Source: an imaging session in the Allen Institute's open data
# A motor cortex neuron drops out of a task that no longer needs it

A mouse was given a water spout driven by one neuron in its motor cortex, and the spout reached its mouth on all 197 trials. That looks like mastery. Yet the neuron's response to the approaching spout was strongest at the start and then faded until it could not be told from chance. The cell's resting glow was enough to bring the water in, so its bursts were hardly needed.

The session therefore shows something its design did not ask about: what a patch of motor cortex does when reward comes almost free and the animal seems to lose interest. At first, a few cells became active in order as the spout approached, and the controlling neuron switched on when the spout passed a particular place. Over 36 minutes this pattern came apart. Activity that ran ahead of the lick disappeared, while activity that came with the lick, though mostly weaker, lasted almost to the end.

## The circuit and the experiment

Layer 2/3 of motor cortex is a network of interconnected excitatory cells that combines input from sensory cortex and thalamus and feeds the deeper layers that command movement. A brain-computer interface gives one of these cells, the conditioned neuron, a direct effect on the world. In published work with this task, mice raised that neuron's activity about 2.2-fold within 40 trials, while most neighbours changed little. Brief bursts produced most of the spout's travel in the last second before reward (Daie and colleagues, 2026, bioRxiv preprint).

Here, 29 hand-picked cells were imaged 58 times a second, 150 µm deep in the primary motor cortex of a head-fixed, water-restricted, ten-month-old male. Its excitatory neurons made the calcium indicator GCaMP8s, which brightens when a cell fires. Signals are given as percentages above each cell's resting brightness at the time, and a burst means a rise of at least 50%. The records do not say how much training the mouse had had.

Each trial began with a tone. The spout then advanced over 7 mm, at a speed proportional to how far the conditioned neuron's brightness exceeded a threshold. It had 10 seconds to arrive, and a lick then released water. It withdrew at least three seconds later, once the neuron had been dim for 0.2 seconds. The cells were also watched for 104 seconds before the task.

All measurements below come from this one session. Mechanisms are interpretations, and published results are named as such.

## Resting brightness did most of the work

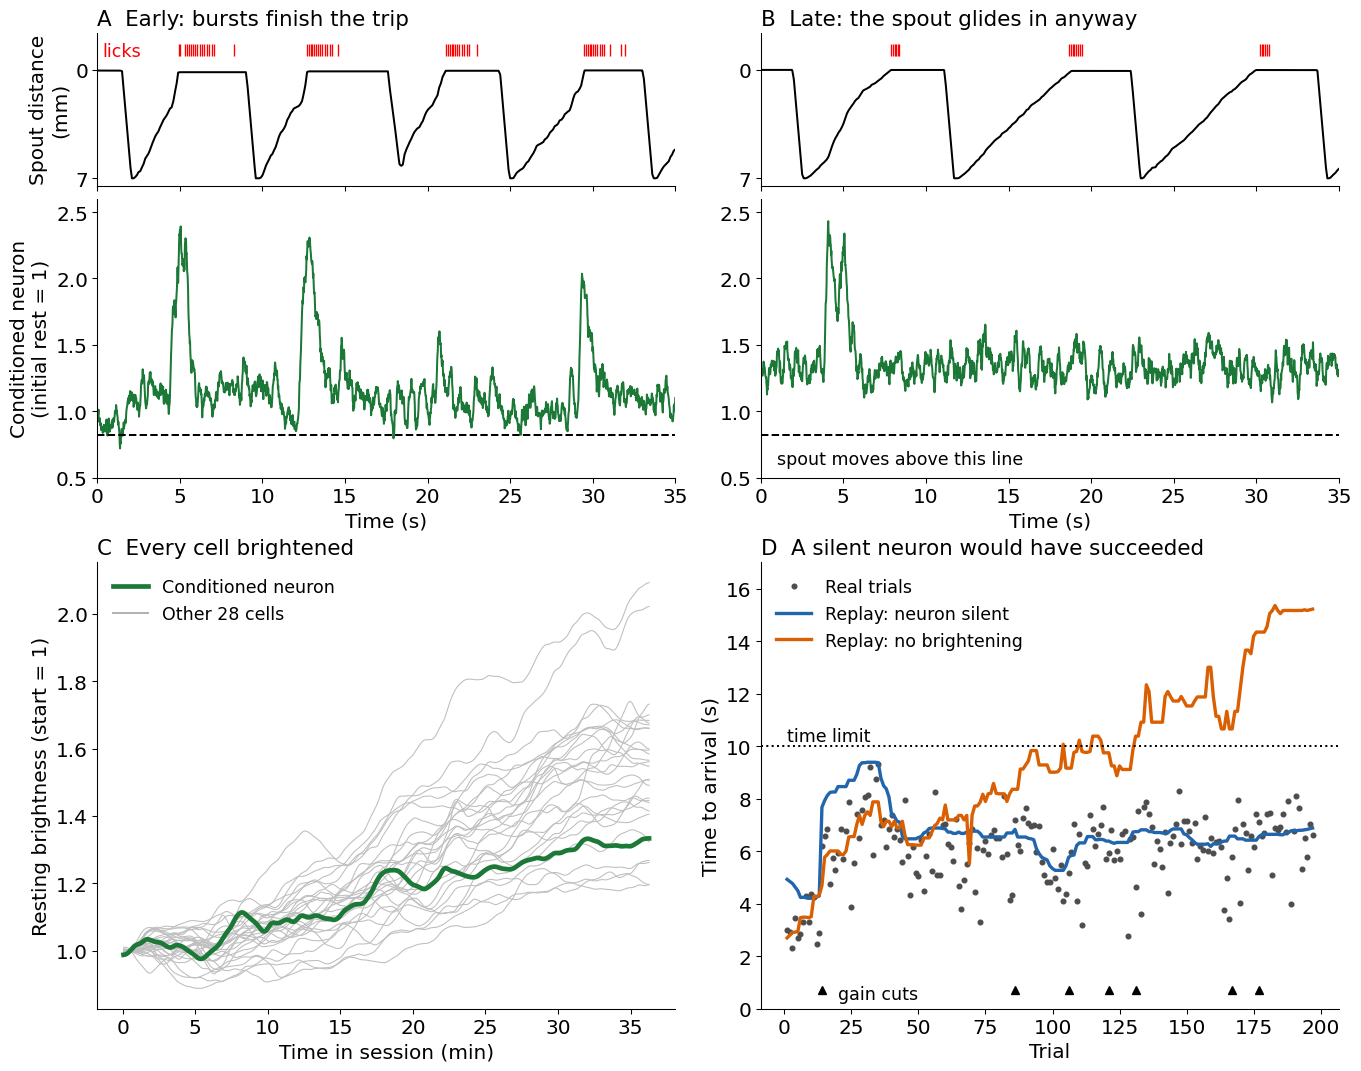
The published protocol puts the threshold at the neuron's median brightness before the task. Here it lay 20% below that level, so the spout crept forward even when the cell was at rest (panels A and B). Resting brightness and imaging noise supplied about 85% of all spout travel, rising from 68% in the first 13 trials to 92% in the last 47. Replaying the session with the neuron held at rest still brings the spout home in time on 196 of 197 trials. A stricter definition of rest gives 77% of travel and 187 trials.

The task was made harder seven times, by cutting the gain between brightness and speed to a final 31% of its starting value. The first cut, at trial 14, doubled the trip from 3.0 to 5.9 seconds. The later cuts had little lasting effect, and trips stayed near 6 to 7 seconds (panel D).

This could be mistaken for a neuron rising to a challenge, but the whole field was getting brighter (panel C). All 29 cells gained resting brightness, by a median of 55%, including cells that almost never fired. The conditioned neuron gained 33%, less than most. Without that drift, its activity would have completed only 6 to 13 of the last 47 trials in time. So widespread a change is probably optical, although its cause is unknown. Its consequence for the circuit is clear: early bursts saved one to two seconds per trial, late bursts saved about half a second, and almost no reward depended on them.

## The conditioned neuron switched on at a place

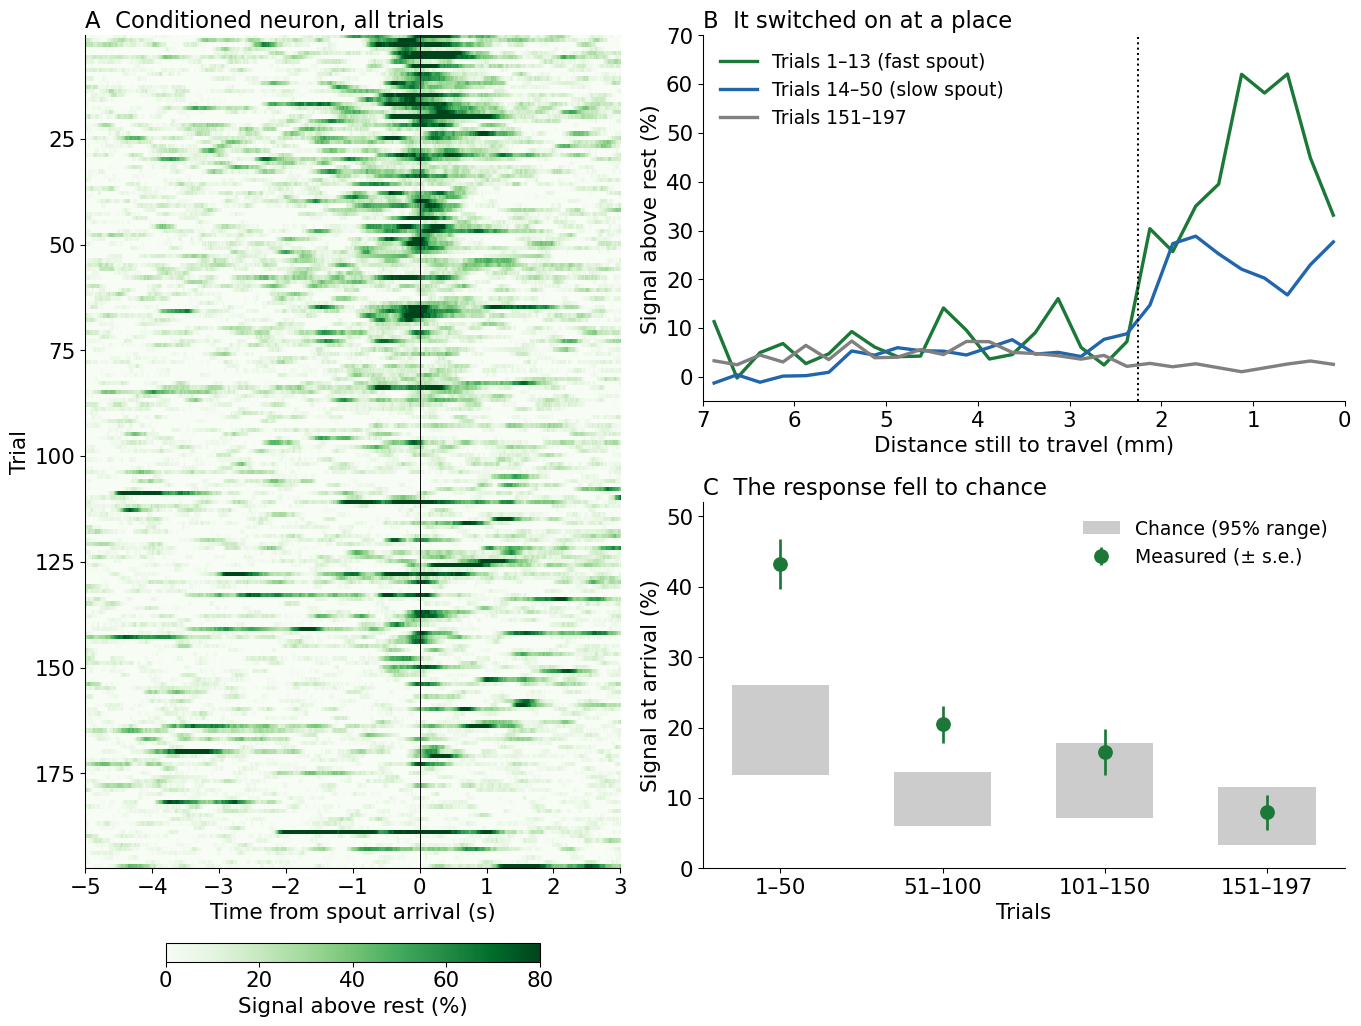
Early in the session the conditioned neuron was tightly tied to the task. It burst within a second of the spout's arrival on 38 of the first 50 trials. Some such coincidence is built in, because a burst pushes the spout to the finish. But trials started at random moments in the same activity would end with a burst only about 17 times in 50. The response was already large on the very first trial, so it was not learned during this session.

The neuron did little after the tone. It stayed near rest for two thirds of the spout's journey and then switched on with about 2.25 mm left to go (panel B; 95% interval 2.0 to 2.5 mm). Its signal averaged 6% over the preceding 2 mm and 25% beyond that point, a step far larger than the feedback loop produces by itself.

The first gain cut provided a natural test. Before the cut, the spout reached this place 2.5 seconds after the tone and 0.6 seconds before the first lick. Afterwards it got there 5.0 seconds after the tone and 1.2 seconds before the lick. The neuron switched on at about the same place in both cases. On held-out trials, spout position explained 14% of its moment-to-moment variation, and time since the tone explained 3%. Time remaining until arrival did better still, at 28%, but that measure is partly circular because bursts cause arrival. A smaller step appeared at the same place in trials 51 to 100, and three neighbouring cells also stepped up there during parts of the session. The brain itself shifted by about 3 µm beyond this point in the first 100 trials, a sign that the mouse moved.

The likeliest explanation is that the mouse sensed the spout at that distance. In the published apparatus, a pole on the spout lets the whiskers track its approach, and layer 2/3 cells of whisker sensory cortex are known to project to motor cortex (for example, Yamashita and Petersen, 2016, eLife). Touch, or a movement triggered by touch, could excite the neuron, which would pull the spout closer and strengthen the stimulus. Such a loop would produce a final rush that looks deliberate without any plan to activate the cell. This is a guess, since no measurement of the whiskers was available.

## The neuron kept bursting but largely left the task

In the second around arrival, the conditioned neuron's signal averaged 43% in trials 1 to 50. It fell to 20%, 17% and finally 8% in the following three blocks (panel C). The chance levels for those four blocks were 19%, 9%, 12% and 7%, so the response was marginal after trial 100 and at chance after trial 150. The step at 2.25 mm vanished too. Halving the gain did not draw a larger response: it averaged 53% in the 13 trials before the cut and 49% in the 13 after.

The cell could still fire strongly. Its bursts had a median size of 75% in the first block and 76% in the last. They became less frequent, falling unevenly from 5.3 to 2.0 per minute, or from 5.7 to 3.8 if counted by absolute size to allow for the brightening. Only 8 of the last 47 arrivals came with a burst, and large bursts now occurred in mid-journey or between trials. What remained of its tie to the task was a rise of about 10% just after the first lick, too late to help much.

The input that tied the cell to the approaching spout therefore seems to have weakened. One reading is that bursts which change the outcome so little receive no reinforcement. Another is that the mouse stopped making whatever movement had recruited the cell. The neighbours favour a general change of the second kind, because cells with no control over the spout faded as well.

## Four cells formed a sequence leading to the lick

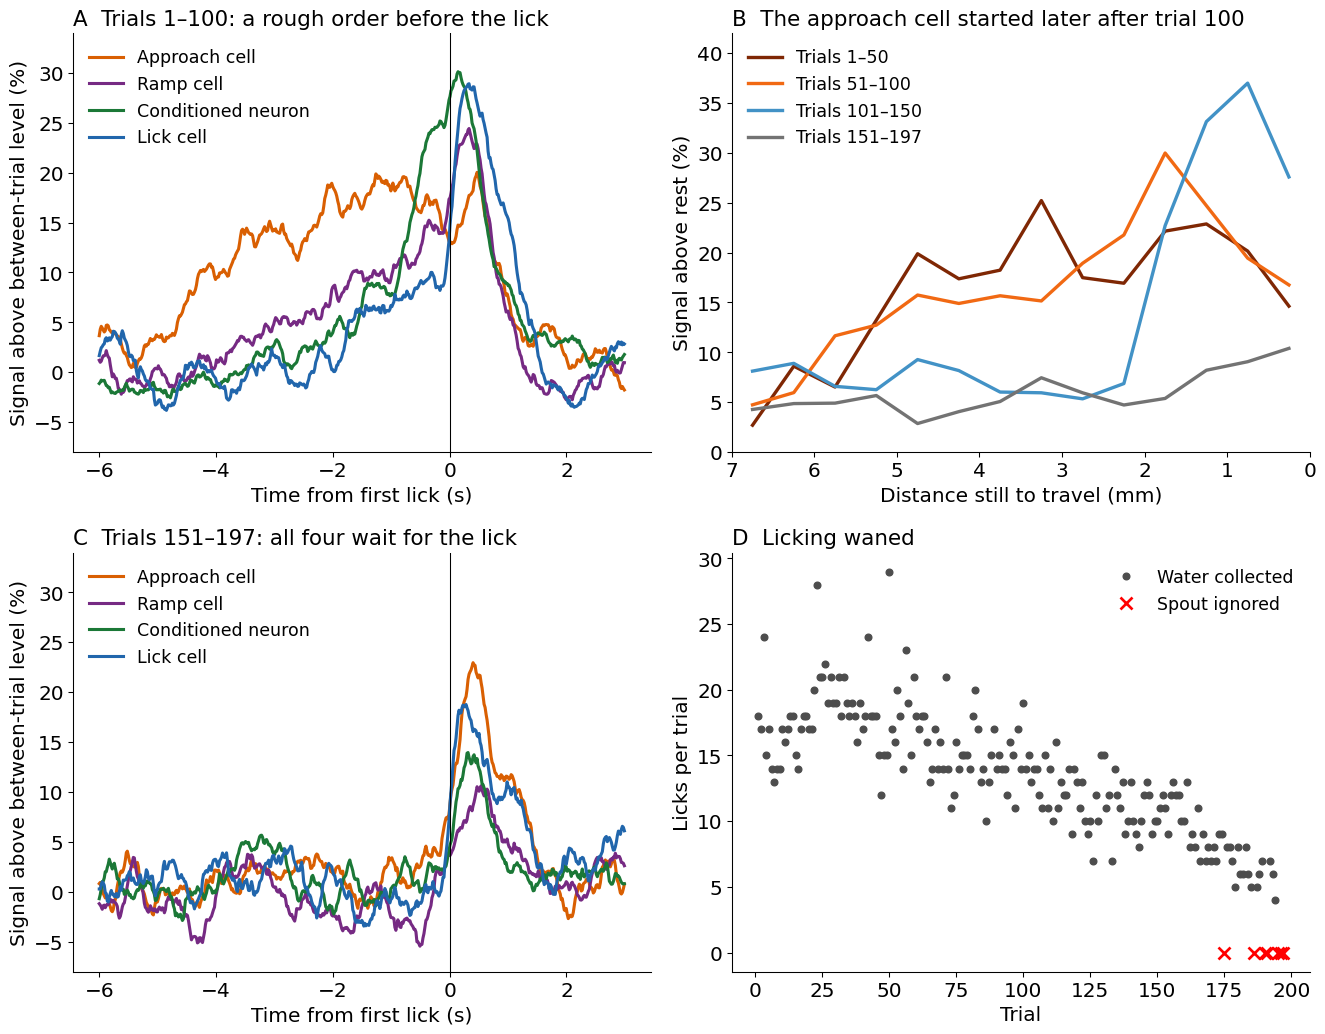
Activity was concentrated in a few cells. The conditioned neuron and three neighbours produced 68% of all bursts during the task, whereas 15 of the 29 cells burst less than once every two minutes. Averaged over the first 100 trials, the four active cells were recruited in a rough order (panel A).

An "approach cell" came first, reaching half its peak about 4 seconds before the first lick and staying active through the journey. A "ramp cell" climbed gradually and reached half its peak about 0.7 seconds before the lick. The conditioned neuron rose more steeply and reached half its peak at 0.6 seconds, too close to the ramp cell to say which led. Last came a "lick cell", whose main rise coincided with tongue contact to within about 0.07 seconds. All four subsided within about a second and a half of the first lick.

The lick cell did not need water to respond. On 47 trials the tongue touched the spout about half a second before water was available. The cell stepped up by 13% at that first touch and by another 12% when water came. Its tie to licking may not be absolute, however. On the seven late trials when the mouse ignored the spout, its variable response could not be distinguished from its by then weak response on nearby rewarded trials.

The order does not imply that each cell drives the next. Correlations among the four were modest, from 0.07 to 0.28. In the first 100 trials, stronger activity in the approach or ramp cell actually preceded a weaker response of the conditioned neuron (correlations of −0.32 and −0.40). The cells more probably follow separate parts of a behavioural sequence, such as attending to the spout, getting into position and licking.

## Anticipation shrank towards the moment of drinking

For 100 trials the approach cell came on with about 5 mm left to travel. It then started later (panel B), at 2 mm in trials 101 to 125 and 1.5 mm in trials 126 to 150. It reached half its peak roughly 4 seconds before the first lick in the first two blocks, 1.5 seconds before it in the third, and 0.1 seconds after it in the last. Its signal one to three seconds before arrival fell from 20% in the first block to 5% in the last, while its signal just after arrival fell only from 23% to 16%.

The ramp cell faded from 30% to 10% at arrival. The lick cell stayed strong for 150 trials, at 35 to 49%, and its activity in the second before the lick even doubled over that time. Its response then weakened too, to 20% in the last 22 trials. In the final block none of the four cells rose ahead of the lick, yet all four still rose with it, by 10 to 18% (panel C).

The body changed in parallel. In the first 100 trials, the brain had already shifted by about 3.5 µm one to three seconds before arrival. Later that advance shift was only about 0.5 µm, so the cells' early activity may simply have accompanied early movements. Licks per reward fell from 18 to 8 (panel D), and all seven ignored spouts came in the last 23 trials. Even so, the mouse kept its timing: in trials 151 to 175, its first lick typically came 0.4 seconds before the spout stopped. The approach cell's early activity was evidently unnecessary for a punctual lick.

Satiety is the simplest explanation. Recordings of about 24,000 neurons across the mouse brain found that thirst gates how a sensory cue spreads and is turned into action (Allen and colleagues, 2019, Science). Here, waning thirst may have raised the amount of sensory evidence needed to set the mouse moving, so that the spout had to come closer. Fatigue, or learning that early effort was pointless, would look similar. Lick counts did not predict the conditioned neuron's response from trial to trial once their shared slow decline was set aside, so the link to motivation rests on parallel trends.

## The departing spout excited cells, and the tone did not

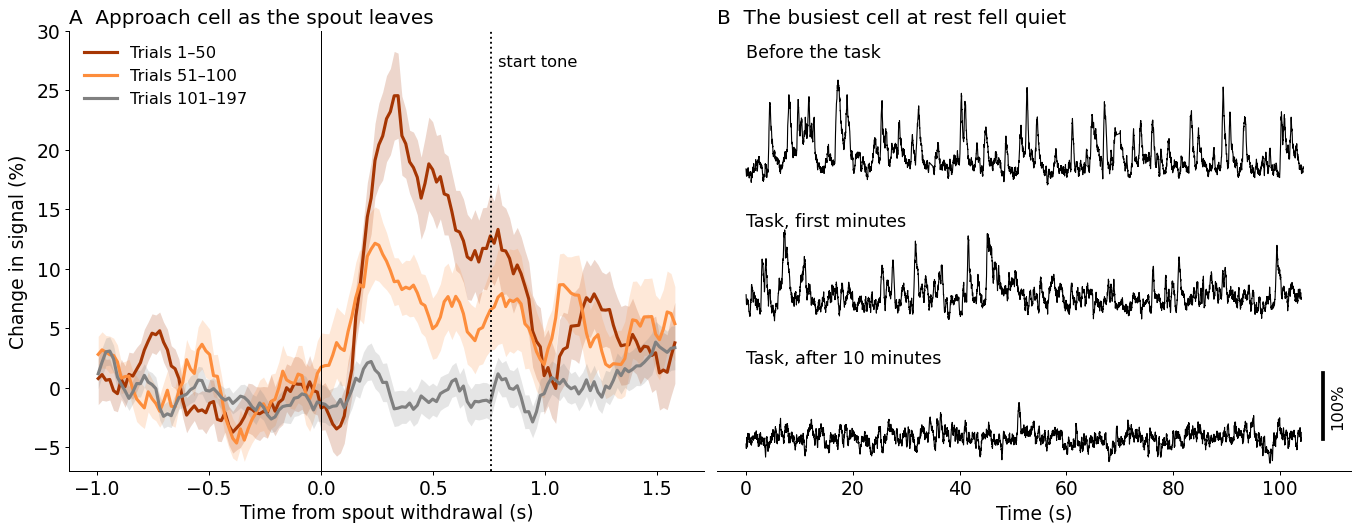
No cell showed a reliable rise in the half second after the start tone. The effective event came three quarters of a second earlier, when the spout pulled away, so the tone brought little news. The approach cell responded to withdrawal within about 0.2 seconds, by an average of 17%, and rose on 43 of the first 50 withdrawals (panel A). A few other cells gave smaller responses of 5 to 10%. The conditioned neuron gave none. Licking cannot be excluded as a cause, because licks at a spout already out of reach went unrecorded.

The approach cell's response halved in trials 51 to 100 and was gone thereafter, although the spout withdrew in the same way each time. Early on, the cell was thus active with motion in both directions, which argues against a pure signal of approaching reward. A brief twitch of the brain accompanied early withdrawals, began at least as soon as the cell's response, and faded along with it. The cell may take part in an orienting movement towards the moving spout, one that the mouse gradually gave up. The twitch itself supplied about a third of the raw signal, and some of the remaining 17% could still be artefact.

## The busiest cell at rest fell quiet during the task

The most active cell before the task was none of these four. It burst 16 times a minute while the mouse had nothing to do (panel B). Its rate dropped to 9 in the first minute of the task and 5 in the second, and averaged 0.6 per minute after the first five minutes. No stretch of the task of equal length contained much more than half as many bursts as the rest period. Six other cells that burst 3.5 to 6.4 times a minute at rest fell to between 0.6 and 1.5, although four of them owed their resting rate mostly to one 35-second spell. The approach, ramp and lick cells stayed active, with no clear increase over rest.

Entering the task therefore seems to have quieted some cells and spared others. Local inhibition recruited by the task, or a shift in arousal, could do this. The evidence is weaker than for the other findings. The rest period was short, and cells picked for being active tend to look quieter later. The busiest cell also dimmed by about a fifth, which could reflect either less firing or a change of focus. Against a simple link to engagement, it did not regain its resting rate when licking waned at the end.

## What can be taken from one session

The brain moved by 5 to 7 µm around arrival during most of the session, and nearly silent cells brightened or dimmed by up to 13% in step with drinking. Those changes are best treated as motion or background light, so this session cannot say what fraction of layer 2/3 is truly engaged by the task. The neighbours' responses are quoted with the pattern shared by the quiet cells removed, and the conditioned neuron's switch point and decline hold with or without it. The approach cell was the most exposed of the four: a 5 µm shift alone brightened it by about 17%. Its early activity and later retreat were still present at moments when the microscope's tracking had just caught up with the brain.

The firmest result is that perfect spout delivery coexisted with a conditioned neuron that was dropping out. The broader suggestion, resting on four cells in one mouse, is that the activity preceding a lick in layer 2/3 depends more on the animal's engagement, or on the movements that go with it, than the activity accompanying the lick does. A session in which bursts were really required, with thirst held steady and the whiskers tracked, would show whether need, motivation or touch keeps such a neuron in the task.

